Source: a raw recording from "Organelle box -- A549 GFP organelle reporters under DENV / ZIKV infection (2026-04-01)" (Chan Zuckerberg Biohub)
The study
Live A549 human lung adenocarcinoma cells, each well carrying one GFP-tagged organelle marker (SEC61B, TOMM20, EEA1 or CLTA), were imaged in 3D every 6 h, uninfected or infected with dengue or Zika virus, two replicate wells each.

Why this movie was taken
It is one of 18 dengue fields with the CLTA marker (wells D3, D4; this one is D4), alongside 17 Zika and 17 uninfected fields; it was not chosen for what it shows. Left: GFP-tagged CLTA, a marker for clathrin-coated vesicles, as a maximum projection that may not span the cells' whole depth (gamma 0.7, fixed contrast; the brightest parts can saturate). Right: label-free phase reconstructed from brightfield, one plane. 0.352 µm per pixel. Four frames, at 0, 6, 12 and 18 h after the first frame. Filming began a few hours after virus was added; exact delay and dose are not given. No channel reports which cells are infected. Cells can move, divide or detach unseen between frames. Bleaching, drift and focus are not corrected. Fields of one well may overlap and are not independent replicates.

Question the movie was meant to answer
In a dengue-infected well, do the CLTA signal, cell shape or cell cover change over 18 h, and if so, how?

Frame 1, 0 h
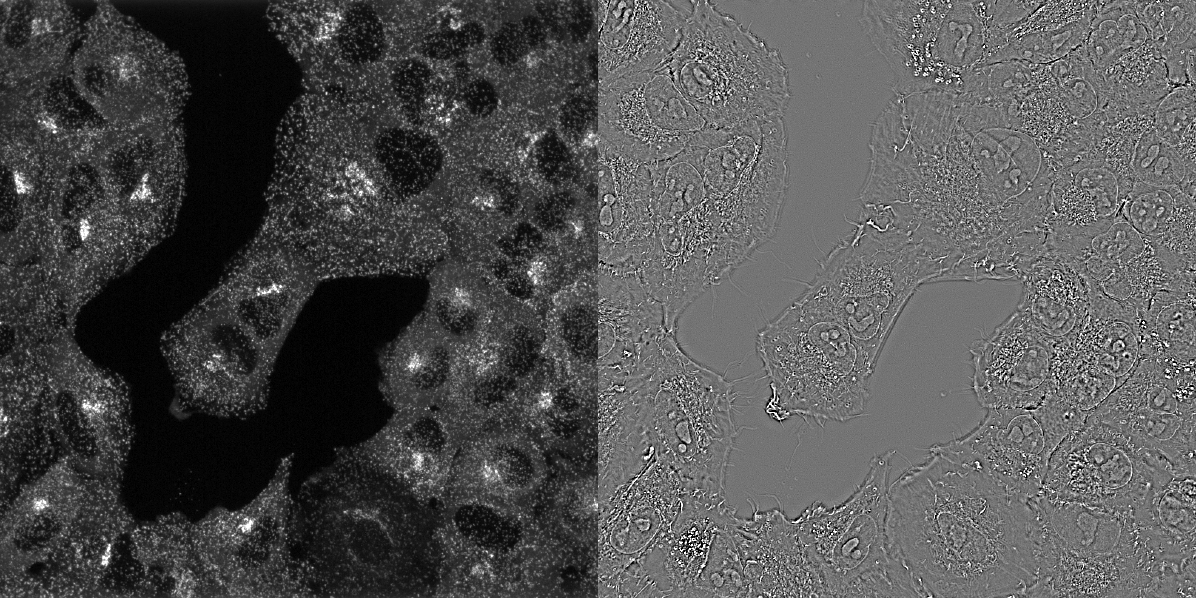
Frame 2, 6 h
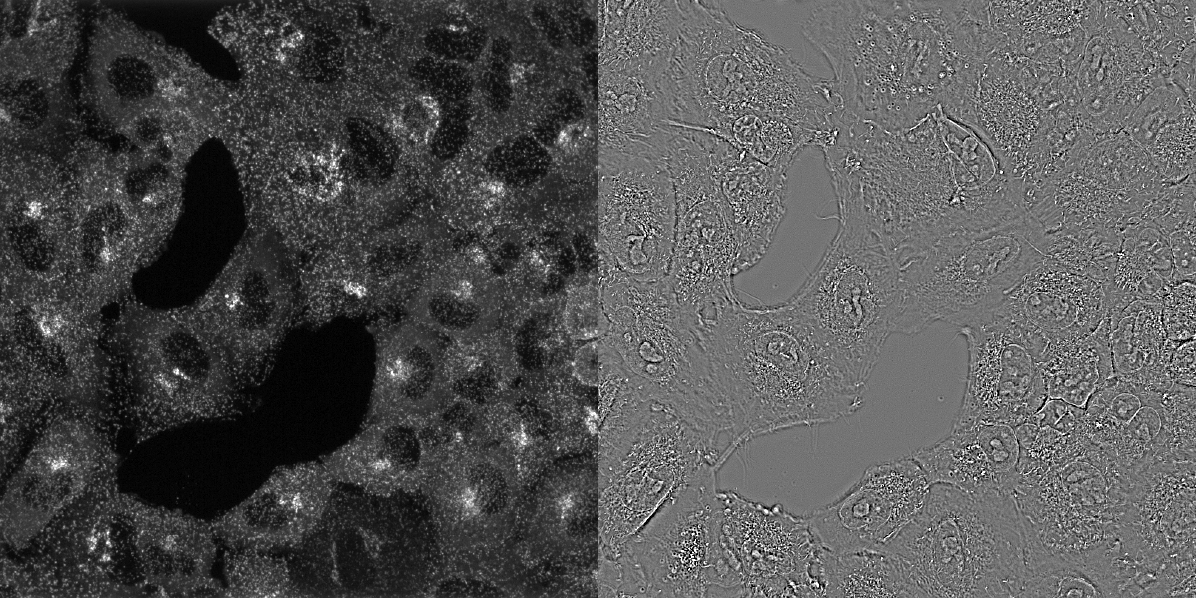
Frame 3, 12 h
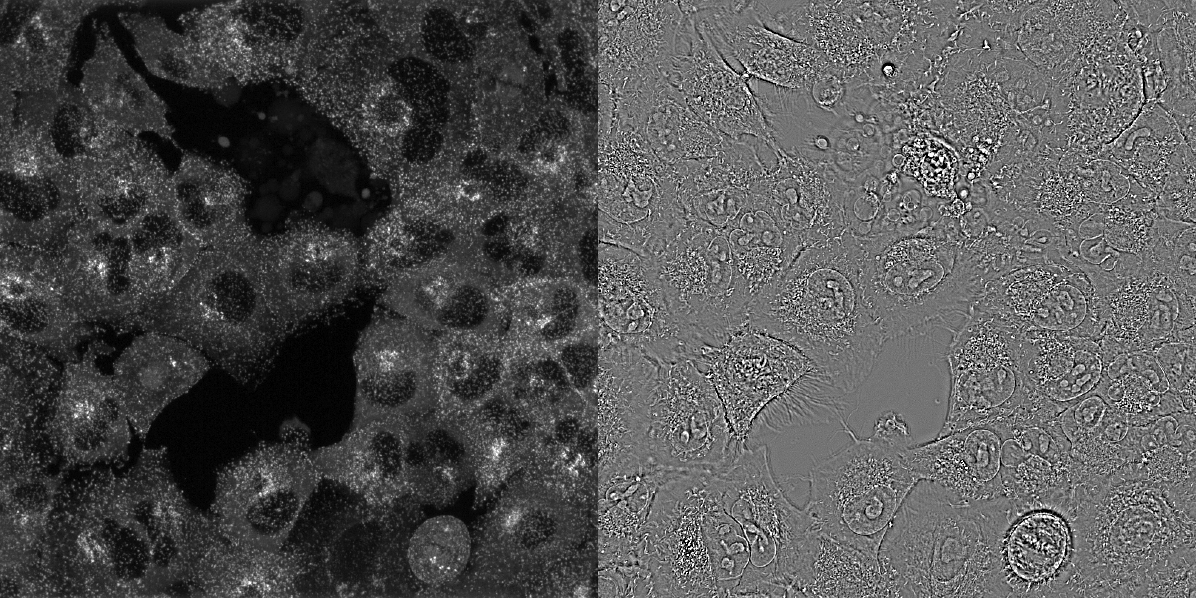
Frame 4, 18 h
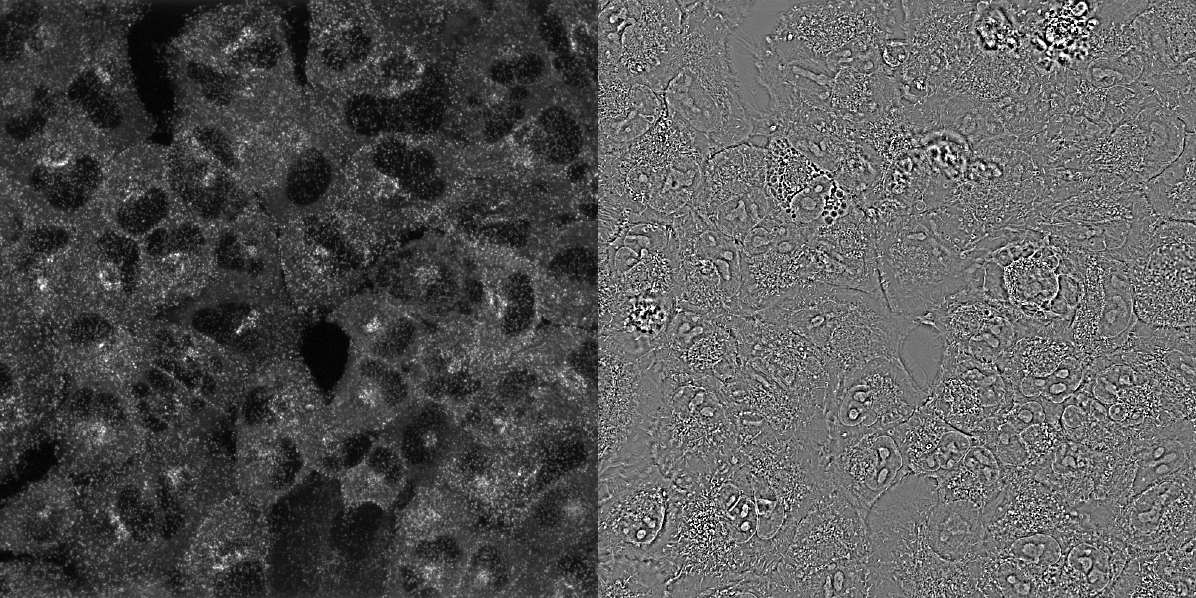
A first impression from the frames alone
The juxtanuclear clathrin pool is lost selectively while peripheral puncta persist. Seen: most cells have a compact bright CLTA cluster at 0 h and only loose patches by 18 h. Puncta at the margins remain dense, and the earlier measurements show area above three times the median falling from 2.1 to 0.2% while the median holds. Known: trans-Golgi and endosomal coats use different adaptors (AP-1, GGA) from plasma-membrane coats (AP-2), so one pool can be lost alone. Inference: either the membranes disperse, or coats leave intact membranes because AP-1 or Arf1 recruitment fails. Uninfected fields keep much more of their clusters, which makes late infection a candidate. Two wells per condition and no infection marker leave the cause open.

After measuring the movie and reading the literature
Clathrin cluster beside the nucleus fades in dengue wells
Over 18 hours the bright clathrin patch beside the nucleus became weaker and more scattered in all three dengue fields measured (two wells) but not in two uninfected fields, while the clathrin dots near the cell edge fell only slightly; whether infection itself causes this is untested.

What cannot be tested comes first: no channel marks infection or Golgi membrane, the raw depth stack is not available, and each condition has two wells. Cause and mechanism are therefore inferred.

Tagged clathrin light chain marks dots across the cell and a bright cluster beside the nucleus, presumably trans-Golgi and nearby endosomes (established knowledge). The first reader proposed that here the cluster is lost while the dots persist. The weakening is real; 'lost' and 'selective' are too strong.

In three dengue fields from two wells, 60 of 120 local clathrin maxima were more than twice local background at 0 h and 25 of 198 at 18 h. In two uninfected fields it was 40 of 80, then 56 of 106. In the main movie, area above three times the median fell from 1.40 to 0.15% while the median held. Core excess fell 30-38% in dengue fields but changed +19 and -9% in uninfected ones. With labels hidden, 32 of 42 dengue clusters looked dispersed or hollow, against 5 of 28 uninfected; I had seen the fields before.

Edge dots fell 5-19% in dengue and 0-7% in uninfected fields, so sparing is relative.

Strong blur does not reproduce the change. In fully crowded tiles, bright area is still 0.29-0.74% in dengue against 1.44-2.13% in uninfected fields. The maximum projection could contribute if cells change thickness or clusters leave the depth. A rough depth proxy shows no condition-wide shift, but rises slightly in two dengue fields, so this is unlikely rather than excluded.

Dispersal or coat loss? Weak maxima multiply in dengue at low thresholds, favouring break-up, but at a higher threshold only in two of three fields. Net excess within 7 µm falls 22-40%, and clusters do not simply widen. I lean to membrane dispersal at even odds, with coat loss possible. AP-1 or Arf1 failure is untested. Rings are not clearly commoner in dengue.

The one Zika field is mixed: core signal is kept, but strong maxima go from 22 of 33 to 23 of 56 and half its crops looked dispersed. I claim no dengue-Zika difference.

The nearest paper I opened reports diffuse GM130 in dengue- and Zika-infected cells at 48 h (PMC8648732). What is left as new is the clathrin marker, live A549 cells, the timing and the relative sparing of edge dots. I found no print report on clathrin in open-access titles and abstracts. TGN46, AP-1 and an infection marker in the same cells would decide.

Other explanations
1. Coat loss from an intact TGN (AP-1, GGA or Arf1 recruitment). For: net excess near the nucleus falls 22-40%. Against: scattered patches and rings remain. About 0.25 as the main event; may co-occur with dispersal. Untested.
2. Well or plate-position effect, or general stress and dying cells (visible at 12 and 18 h in the main movie). For: condition is tied to well. Against: both dengue wells agree, as do both uninfected wells. About 0.13.
3. Crowding. For: UN2_5 bright area falls about 2-fold as cover rises. Against: tiles of at least 95% cover still differ (0.29-0.74% against 1.44-2.13%). About 0.03.
4. Bleaching or focus. For: DENV2_4 dims at 18 h (median 89 to 79) and puncta contrast falls in all dengue and uninfected fields. Against: local normalisation and the blur control. About 0.04.
5. Projection: clusters leave the projected depth, or a change in cell thickness alters the maximum. Nuclear-shadow level, a rough depth proxy, stays at 0.44-0.57 in all conditions, though it rises in two dengue fields (0.44 to 0.50, 0.48 to 0.55). Not excluded without the stack. About 0.05.

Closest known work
Nearest: PMC8648732 (opened). Same: dengue makes a juxtanuclear Golgi marker diffuse. Differs: fixed Vero, BHK-21 and C6/36 cells at 48 h, cis-Golgi GM130, no time course, Zika equally affected; dengue NS1 alone sufficed. Searching its text for clathrin and TGN returned no such result. Left as new: clathrin, live A549 cells, timing within the 18 h filmed, relative sparing of edge puncta.
PMC8699624 (passages opened): Golgi (GM130) at the core of and around the Zika viroplasm at 24 h; toroidal viroplasms with dengue-2 at 24 and 48 h. Differs: SNB19 cells, no clathrin in the passages; the Golgi staining described is in Zika.
PMC10754076 (passages opened): dengue and Zika replicate in perinuclear compartments built from ER. Differs: ER marker.
PMC2592694 (abstract only): clathrin in dengue entry, a different stage.

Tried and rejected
Hollow rings as a dengue hallmark: 10/42 dengue, 3/28 uninfected, 2/14 Zika; not claimed.
In-place broadening: mid/core ratio 0.27 to 0.38, 0.45 to 0.39, 0.37 to 0.39 in dengue; not supported.
Area above 2x the median does not separate conditions (3.27% main, 3.60% UN2_5 at 18 h); 2.5x and above does. The effect lies in the bright cores.
Total loss: not supported. In the main movie maxima density times mean excess is nearly conserved (1.05 x 681 to 1.64 x 433), but DENV2_4 falls about 21% by the same product, and it depends on the detection threshold.
Strict selectivity: not supported; edge puncta also fall a little more in dengue.
Zika as unaffected: not supported; strong share falls 22/33 to 23/56 and 7/14 crops looked dispersed.
Per-cell tracking was not done: cells cannot be followed securely over 6 h gaps.

